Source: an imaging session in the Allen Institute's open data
# VIP interneurons settle at levels that depend on which familiar picture is repeating

Show a trained mouse the same photograph again and again, and the VIP interneurons of its visual cortex are expected to do something fairly simple: fall quiet at each flash and climb during the grey gap that follows. In this mouse, that rhythm rode on top of a slower and often larger signal. Within a few seconds of repetition, most cells settled at a level that depended on which picture was being repeated. One picture raised most of the cells in primary visual cortex, a few of them several-fold. From the levels of 75 interneurons, the picture could be named, out of eight, on 72% of flashes.

The patches recorded in four visual areas also disagreed. They favoured different pictures, and in one of them the best-known VIP response, the climb when a flash is left out, was almost absent.

## The circuit and the experiment

VIP cells are inhibitory neurons named for the vasoactive intestinal peptide they make. Other work has established that they inhibit somatostatin (SST) interneurons, which inhibit pyramidal cells, so VIP activity can release the local circuit from inhibition. SST cells inhibit them in return. Running excites VIP cells, whereas high-contrast stimuli tend to suppress them (Millman et al., 2020, eLife). Familiar pictures suppress them too, and omitted pictures let them ramp up (Garrett et al., 2020, eLife).

Here, VIP cells carrying the calcium indicator GCaMP6f were imaged 165–305 µm deep, about 11 times a second, simultaneously in four areas of a seven-month-old male mouse, head-fixed but free to run. There were 30 cells in primary visual cortex (V1), 14 in the lateromedial area (LM), 18 in the anterolateral area (AL) and 13 in the anteromedial area (AM); the dimmest may be fibres rather than cell bodies. Activity is given as the percentage rise in fluorescence above a cell's quiet level (ΔF/F), and differences in percentage points.

For an hour, a picture flashed for 0.25 s every 0.75 s. It repeated for typically ten seconds and then changed, and a prompt lick at the change earned water. Occasionally a flash was omitted. Five minutes of grey screen came before and after the task, and a short film came last.

The mouse knew these eight pictures from 57 earlier sessions. For the first 38 minutes it caught 76 of 126 changes, licking after a median of 0.46 s, and it often licked prematurely or just too late. Then it largely gave up and caught 8 of 121. It ran for 85% of the hour, and ran faster after giving up. Leaving the task and standing still were therefore separate things in this animal.

## The picture sets a level

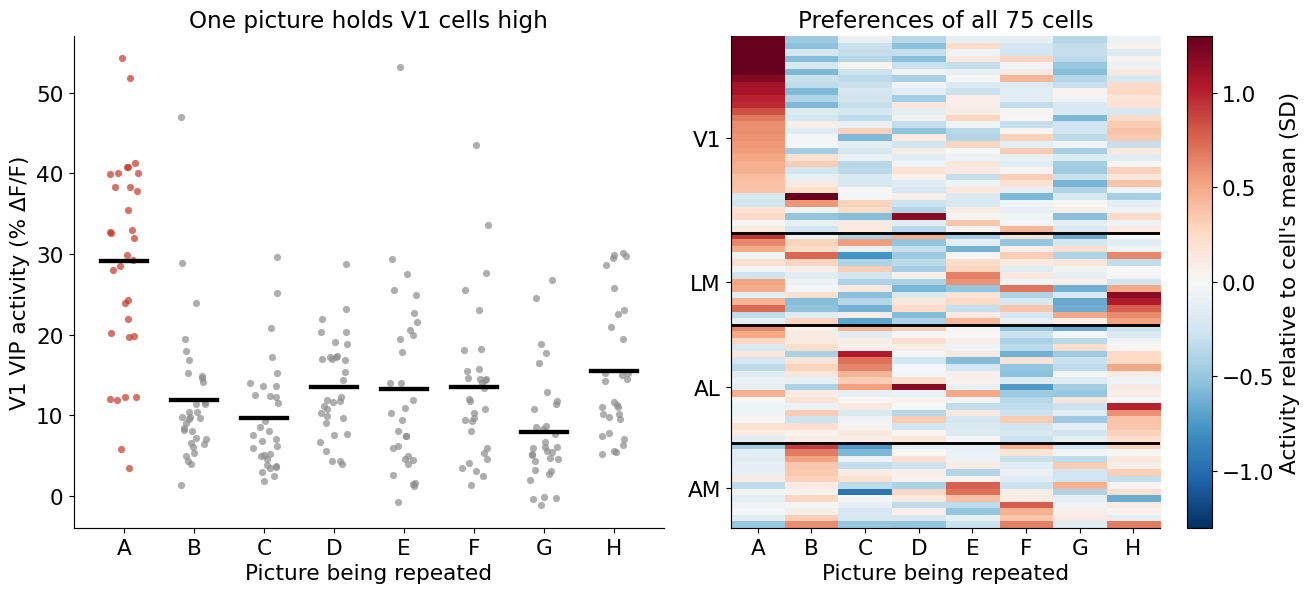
*Left: mean V1 activity from the fifth flash onward, with one dot per run of repeats. Right: one row per cell, with red marking the pictures that raised it. The letters are arbitrary.*

**Four in five cells distinguished the pictures by their sustained activity.** Once a picture had been repeating for three seconds, its identity affected 60 of the 75 cells, including more than half in every area. In V1 the cells largely agreed: 23 of the 27 selective cells were most active during the same picture, here called A. The V1 population averaged 29% during A and 12% during the other seven. Five cells supplied two-thirds of that difference, and the median cell rose from 6% to 11%. The flash-by-flash rhythm was no bigger during A, about 4 points as for the others. The whole oscillation was lifted, so the cells remained high through the grey gaps.

Picture A did not simply excite the mouse. Running speed, pupil size, gaze and licking did not differ detectably between pictures, and just as many cells were selective after allowing for them. A came first in the early, middle and late parts of the session. Nor did the other areas share V1's strong preference. LM was most active during H, with A second, AL during C and H, and AM during B, with A near the bottom of its list. The glow around the cells also carried picture information, but 21 of those 27 V1 cells still preferred A when it was subtracted in full.

A plausible explanation is that each small patch of cortex sees its own part of the photograph. If picture A has little contrast where the V1 patch looks, it would recruit less SST inhibition there and leave the VIP cells freer to fire together. This is a guess, since neither the pictures nor the cells' receptive fields were available, and each flash of A still pushed the cells down. It also needs some cell-specific input, because a few strongly active V1 cells preferred B or D while their neighbours preferred A.

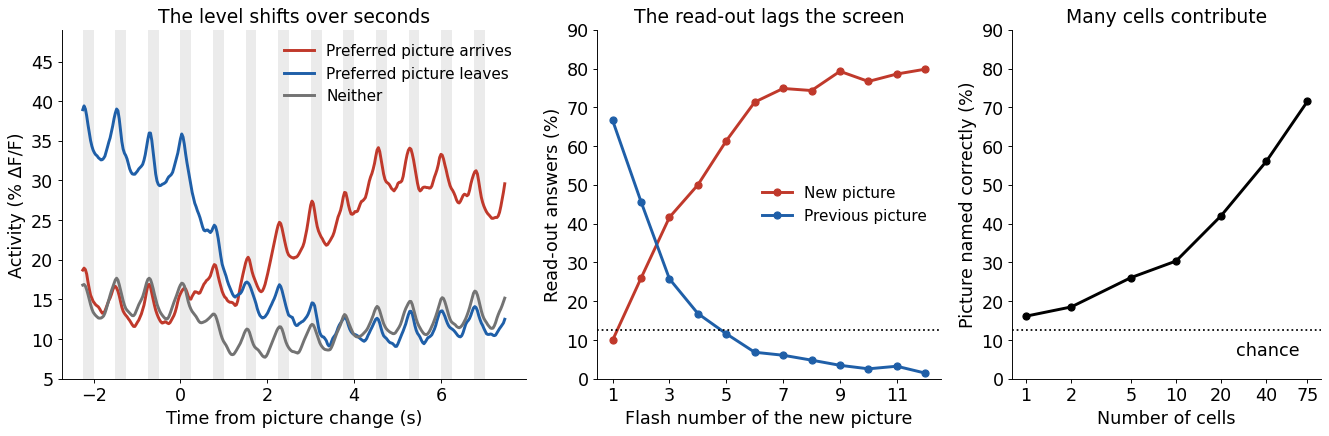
*Left: 49 selective cells around a change, with preferences established on separate trials; grey bars are flashes. Middle and right: reading the picture from the cells' fluorescence, which trails their firing, with chance dotted.*

**In V1 the level took seconds to form.** When a cell's preferred picture arrived, little happened on the first flash. Activity then grew with repetition and levelled off after about 4.5 s, at 30% compared with 13% for other pictures. In V1 the difference needed about 2 s to reach half its final size (95% interval 1.6–2.6 s) and about 1 s to halve when the picture left. Build-up also followed missed changes, so recovery from drinking cannot be its whole cause.

Calcium signals are sluggish, and some of this delay belongs to them. But the V1 population's fluorescence could halve in 0.4 s when a flash ended an omission, and firing events inferred from the fluorescence also grew over several flashes. Selective cells elsewhere got halfway in about a second or less, and they rose no more slowly than they fell.

V1 VIP cells are known to sensitize, growing more active over seconds of continuous stimulation, while most SST cells weaken (Heintz et al., 2022, Nature Communications). The build-up here may be that same shifting balance, carried across the gaps between flashes and differing from picture to picture.

**Together the cells identified the picture, better with each early repeat.** A linear read-out, tested on stretches of the session it had not seen, named the established picture on 72% of single flashes. Chance is 12.5%, and running, licking, eye measurements and brain movement together managed 15%. One cell gave 16% on average, ten gave 30%, twenty 42% and forty 56%, with no ceiling in sight. The 14 LM cells (53%) beat the 30 V1 cells (40%), probably because their preferences were more varied.

On the first flash of a new picture, the read-out still named the old one 67% of the time and the new one only 10%, and the new picture took the lead on the third flash. During omissions it named the current picture 56% of the time. Much of this persistence is probably lingering calcium. Allowing for a signal that halves in 0.4 s cut the old picture's lead to 39% against 23%, and a somewhat slower decay erased it, so the cells need not have kept firing for the old picture. The step in activity across the first flash already identified the new picture 30% of the time. What survived these allowances was the gradual sharpening over five or so flashes, long after the mouse would have licked. That seems better suited to setting the local circuit's operating level than to announcing a change.

## Omissions divide the areas

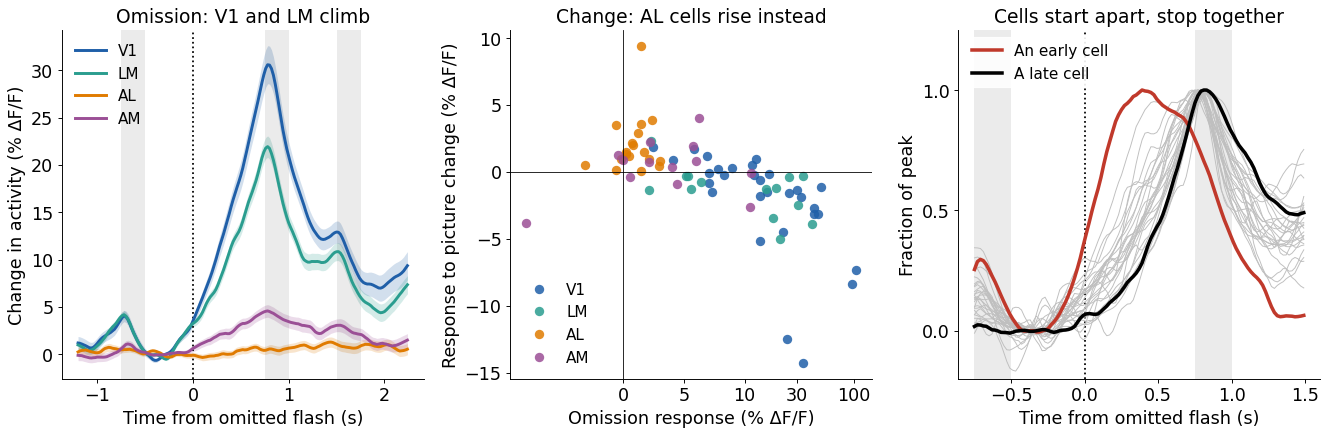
*Left: area averages around 172 omissions, with standard errors. Middle: each cell's responses to omissions and changes; the horizontal axis is compressed above 10. Right: the 28 strongest V1 and LM omission responses, scaled to their peaks; the red cell is one of the few that peaked well before the picture returned.*

**V1 and LM cells climbed during omissions, while AL cells responded to changes.** Virtually all 44 cells in V1 and LM rose when a flash was left out. Relative to ordinary flashes, the average rise was 24 points in V1 and 17 in LM, but 3.5 in AM and less than 1 in AL. Small rises were detectable in 9 of 13 AM cells and 4 of 18 AL cells. The ordinary ramp between flashes followed the same order: it appeared in 36 of the 44 V1 and LM cells and 9 AM cells, and was essentially absent in AL. Five LM cells separated omissions from flashes with a score of 0.84, on a scale where 0.5 is chance and 1 is perfect. All 18 AL cells together reached 0.63.

Dim cells would make responses look small, but that does not explain AL. Measured against each cell's own fluctuations, its omission response was still only about a tenth of V1's, and the eight AL cells with the clearest signals rose by just 0.2 points.

AL cells did react when the picture changed. Nine of 18 rose and none fell, for an average gain of 2 points within the first three-quarters of a second. The rise survived on 82 changes that drew neither a lick nor a slowing of the run, so it did not need an overt response. Yet a similar rise accompanied mistaken licks to an unchanged picture, so it was not purely visual either. In V1 and LM, 16 cells fell at changes and only two rose, but that early fall largely vanished when the mouse neither licked nor slowed.

This split was unexpected. Garrett and colleagues saw no major difference between V1 and AL and pooled them. VIP cells in this part of AL may receive a different balance of excitation and inhibition, or the patch may have looked at a part of the visual field that the pictures drove poorly. It was not blind: ten of its cells distinguished the pictures and eight followed the film above chance. One patch in one mouse cannot characterize an area, but it does show that the omission signal need not reach all of visual cortex at once.

**Cells climbed at different times, and the next picture stopped them together.** Individual V1 and LM cells reached half their peak between 0.05 and 0.55 s after the missing flash was due. The order was repeatable between alternate omissions (rank correlation 0.62), though differences in calcium handling may contribute. It was an order among cells and not between areas: the V1 and LM averages both reached half height at 0.37 s, with any lead under about 40 ms. Then 40 of the 44 cells peaked between 0.7 and 0.9 s, as the next picture appeared. On ordinary flashes, too, fluorescence turned downward within one imaging frame of picture onset.

The climb was under way before the flash was due. In V1 it steepened from 12 points per second just before that moment to 26 just after and 46 near the end. This fits cells escaping at their own rates from inhibition that each picture reimposes. Electrical recordings in this task likewise show ramps passing uninterrupted through the omitted flash (Nitzan and Buzsáki, 2025, Science Advances). An added expectation signal cannot be excluded, because the flash interval never varied.

## Running, grey screens and reward

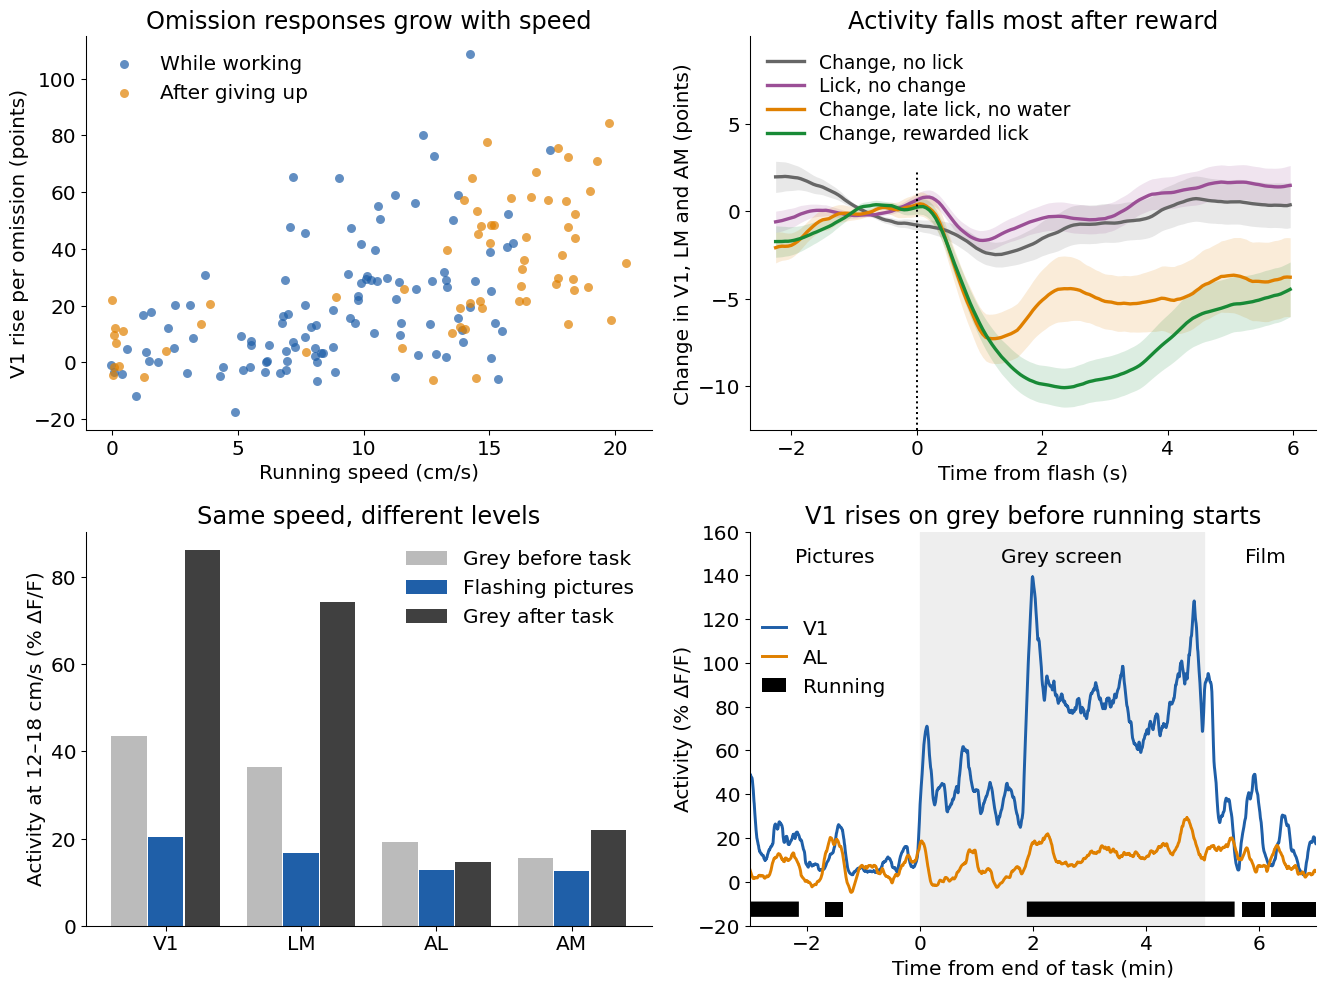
*Top left: one dot per omission. Top right: average activity outside AL after four kinds of event, smoothed over one flash cycle, with standard errors. Bottom: activity at matched running speed, and around the end of the task, both measured from each cell's quiet level during the task.*

**The visual signals grew with running, whether or not the mouse was working.** The V1 omission response was about 5 points when the mouse stood still, 13 when it walked and 31 when it ran faster than 8 cm/s. The picture signal depended on movement in the same way. During picture A, V1 cells averaged 32% in the running mouse and 6% in the stationary one, and the picture read-out fell from 81% to 34% correct. Still periods were few, with only 16 omissions among them, but the omission response also grew with speed across all trials (rank correlation 0.60).

Giving up weakened neither signal. Omission responses were in fact larger afterwards, and faster running accounted for the difference. A read-out trained while the mouse worked was still 69% correct after it quit. The likely arrangement is that locomotion adds excitation and the picture controls how much of it gets expressed.

The pupil added a little. In the well-tracked first half of the task, each area's activity correlated with pupil size at about 0.2–0.3, and somewhat less after allowing for running. Omissions did not dilate the pupil. Rapid eye movements shifted area averages by less than one point.

**A plain grey screen released V1 and LM cells, even without running.** At matched running speeds, V1 cells averaged 43% on the grey screen before the task, 20% during the flashes and 86% on the grey screen afterwards. LM behaved similarly, while AL and AM changed much less. The mouse happened to be resting when the task ended. V1 rose from 8% in the last minute of pictures to 43% over nearly two minutes of grey, doubled again when running resumed, and fell back during the film. So these cells have a strong drive besides locomotion, which the pictures seem to hold in check.

If that drive were fixed, the two grey periods should have matched. The pupil was roughly 40% wider in the second, though poorly tracked, so higher arousal is a candidate. A rebound from an hour of stimulation is another.

**Reward was followed by a widespread fall, part of which needed no water.** Between 1.5 and 3 s after a successful detection, while the mouse drank, 53 of 75 cells were less active than before the change and only three were more active. V1 dropped from 17% to 6%, LM from 15% to 6% and AM from 11% to 5%. One AL cell went conspicuously the other way, rising from 20% to 50%.

The mouse slowed to drink, and its brain shifted slightly. Slowing predicted about a third of the V1 fall, and slowing and shift together about 70%, but they left most of the fall in LM and AM unexplained. Cells slipping out of focus are unlikely to be the whole cause, because the ramp between flashes in V1 and LM more than halved while the cells dimmed by only a quarter.

Ignored changes and licks to an unchanged picture lowered V1 by only about 1 point. But on 35 changes answered too late to earn water, V1 fell by 8.5 points and LM by 5, while AM did not fall. Acting on a change may therefore start the fall in V1 and LM, and drinking may deepen it and extend it to AM.

This contrasts with the cortex-wide activation of VIP cells by reward reported in mice first learning an auditory task (Szadai et al., 2022, eLife). Perhaps a fully expected reward no longer excites them. Reward and sustained licking cannot be separated here.

The cells reflected the outcome without foretelling it. While the mouse was working, their activity just before a change separated hits from misses no better than chance (0.54 on the scale used above), although about 30 of the 50 misses were merely late licks. Afterwards, when only hits brought drinking, it separated them almost perfectly (0.95). Changes to picture A were caught about as often as the rest, 9 of 14 against 67 of 112, although so few trials could hide a modest effect.

## What this suggests

In this mouse, the activity of a VIP cell depended on which picture had been repeating, how long ago it last flashed, whether the animal was running or drinking, and where in the cortex the cell sat. VIP omission responses have been described as a broad context signal that is not specific to the stimulus (Najafi et al., 2025, iScience). The average V1 rise here was indeed similar across pictures, but the level from which it started was specific and local, and in 7 of the 30 V1 cells the rise itself depended on the picture.

If these cells inhibit SST cells as they do elsewhere, each familiar scene would gradually lay down its own pattern of disinhibition across visual cortex, strongest when the animal runs. That last step is a hypothesis, because no SST or pyramidal cells were recorded. It predicts that SST cells in this V1 patch would be least active during picture A, and that shifting the picture across the screen would move the effect to another patch.

